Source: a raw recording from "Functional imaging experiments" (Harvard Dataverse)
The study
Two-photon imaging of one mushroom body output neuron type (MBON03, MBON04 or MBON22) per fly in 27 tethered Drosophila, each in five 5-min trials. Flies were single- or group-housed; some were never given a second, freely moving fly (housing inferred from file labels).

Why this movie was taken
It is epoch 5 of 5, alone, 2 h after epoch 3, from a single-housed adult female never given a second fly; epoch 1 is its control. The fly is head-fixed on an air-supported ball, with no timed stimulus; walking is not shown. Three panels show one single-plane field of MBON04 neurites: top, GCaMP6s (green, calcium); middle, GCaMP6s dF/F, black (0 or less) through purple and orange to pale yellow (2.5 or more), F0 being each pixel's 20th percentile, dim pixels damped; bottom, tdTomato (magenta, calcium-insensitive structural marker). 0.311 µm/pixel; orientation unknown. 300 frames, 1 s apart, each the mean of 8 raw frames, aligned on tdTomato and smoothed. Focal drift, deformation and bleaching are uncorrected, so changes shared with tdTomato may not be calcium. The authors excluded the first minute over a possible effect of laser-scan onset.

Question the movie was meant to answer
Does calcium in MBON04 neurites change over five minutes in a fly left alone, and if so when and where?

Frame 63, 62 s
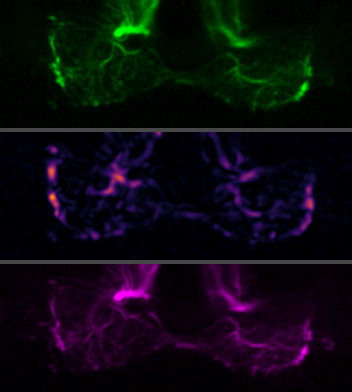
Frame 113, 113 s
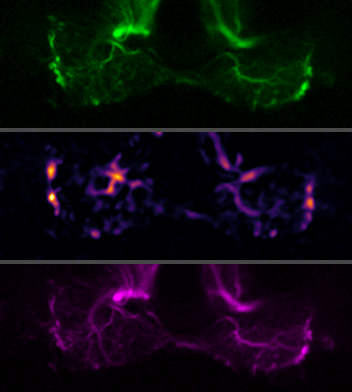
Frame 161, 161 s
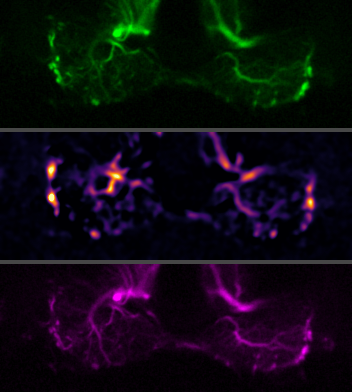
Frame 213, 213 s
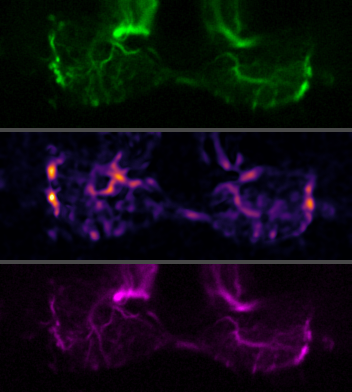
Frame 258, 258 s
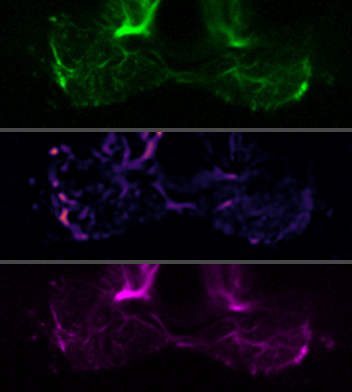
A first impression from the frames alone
MBON04 calcium rises when the slow brain rocking fails, and rises before the missed beat. From 60 to 215 s the kymograph shows a steady alternation between the arbor and arc planes. It has one long gap in full excursions (about 116-144 s) and one skipped or reduced beat near 212 s. Depth-matched GCaMP6s/tdTomato rises at 119-120 s and 208 s, each before the next beat was due, so recovery from a movement cannot have started these two rises. The background predicts no link between an output neuron's calcium and a slow internal rhythm. A state that raises MBON04 activity and suppresses a visceral or proboscis motor rhythm is one guess. The coupling rests on two episodes here, plus epoch 4 as reported in the notes.

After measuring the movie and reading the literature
Memory-neuron calcium rises as brain rocking falters
In one recording of one fly, calcium in a memory-output neuron rose by about 10-20% twice while the brain's ten-second rocking was weakened, but a second recording of the same fly supports the link only in some tests, and high calcium did not always go with weak rocking.

What could not be tested comes first: no behaviour, no other fly, no z-stack. One test that a graded coupling needs, whether calcium before a beat predicts its size, was not significant in either rhythmic movie.

In this recording the brain rocks through the focal plane every 8-12 s. A depth index built from tdTomato alone shows full beats to frame 114, weak irregular movements until about 144, partly recovered beats to 201, and a beat due near 210 reduced to a small movement at 212. The top-edge reflection left by alignment shows small displacements in the gap, so beats weaken rather than vanish.

MBON04 calcium rises in both stretches. Against frames of most similar tdTomato, GCaMP is up 10-18% in the arbors and 15-30% in the midline link, with tdTomato within 3% and green outside the tissue flat. Regular-beat frames show -1 to +2%; a second control during weaker resumed beats shows +2 to +12%. The rises start at 118 and 206-207. Using every frame as the matching pool they are smaller but remain. Eight-frame averaging and smoothing could hide fast mixing of depths; both channels share it, but unequal axial blur is not excluded.

Counts: in this movie to frame 215, high-calcium slots were weak in 3/3, 3/3 and 2/3 for three slot phases, low-calcium slots in 2/16, 1/16 and 1/15. Envelope correlation is -0.83. In epoch 4 it is -0.65, yet the slot test there is not significant (p 0.10-0.40). Epochs 1-3 have no stable rhythm; a looser correlation is positive in epoch 1. The p-values rest on few bouts.

Order is unsettled. Both rises here precede the next due beat, so its failure did not cause them. But at 117-118 the tissue already moves oddly; only 206-207 has no clear precursor. In epoch 4 the onset falls at 133-134 or 159 depending on the baseline, the latter after beats had failed. Of 8 sustained rises in the two movies, 3 were followed by a full-range beat. High calcium is therefore not a switch.

A shared state, such as walking, is the best account and is inferred. The nearest paper opened shows walking raising activity across the brain, with some mushroom body trials leading. Beta'2mp is not among the MBON types listed as suppressing proboscis extension; the crop contracts about nine times a minute when empty, a possible, unproven mover. New is only the co-occurrence, in one fly. The record does not mention it; the source paper was not found. Aligning archived treadmill and face data to these rises in all 27 flies would decide.

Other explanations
1. MBON04 activity suppresses a visceral or proboscis rhythm, about 8%. For: 2 of 2 rises here precede the due beat. Against: 3 of 8 rises followed by full beats; epoch 4 onset may follow the failure; beat-by-beat tests not significant; beta'2mp is not among the MBON types listed as suppressing proboscis extension.

2. Altered movement raises calcium by feedback, about 15%. For: abnormal movement in the same second at 117-118, and before the all-frame onset in epoch 4. Against: no clear precursor at 206-207.

3. Coincidence of two slow processes in one fly, about 20%. For: few bouts, autocorrelation, epoch 4 slot tests not significant, no test in epochs 1-3. Against: this movie's slot test and envelope correlations.

4. Residual depth, motion or averaging artefact, about 7%. For: tissue leaves the plane, each frame averages 8 raw frames, and images are smoothed; unequal axial responses of the two channels cannot be excluded without a z-stack. In epoch 4 frames 54-58 matched tdTomato itself rose 5.7% in one arbor. Against: flat tdTomato and background here, near-plane restriction.

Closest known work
Nearest: PMC10168698 (opened, passages): in tethered flies walking raises activity across most brain regions, and some mushroom body regions show trials rising before walk onset. Same: spontaneous, possibly state-linked activity in tethered flies. Differs: no MBON04 readout or slow brain rhythm in the passages read. What is left as new is only the co-occurrence of an MBON04 calcium rise with weakening of a 0.1 Hz brain movement.

PMC6986700 (opened, part read): activating several MBON types inhibits proboscis extension; the types listed do not include beta'2mp, and the extension is evoked.

PMC5363830 (opened, passages): crop contracts about 9/min empty, 13-29/min with fluid, raised by serotonin, silenced by octopamine; a slow rhythm of similar order to the 6/min here, but no brain motion or MBON imaging.

PMC7582864 (opened, passages): social attraction and mushroom body; no relation to this in the passages. PMC7316511 (opened): no match for muscle 16 or pulsation terms.

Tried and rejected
Bleaching, laser power and stray light; duplicate frames and saturation. Depth, by matching and near-plane restriction. Tests that came out against the reading: beat-by-beat prediction, epoch 4 slot test and 3 of 8 rises followed by full beats, non-null second spatial control, positive correlation in epoch 1. Left, right and bottom reflection widths uninformative; the top edge usable but coarse. In this movie after 216 the tissue rests at another depth; including it slots give 6/6, 6/6, 4/6 high-calcium slots weak, but 7/22, 5/21, 7/21 low-calcium slots weak too.

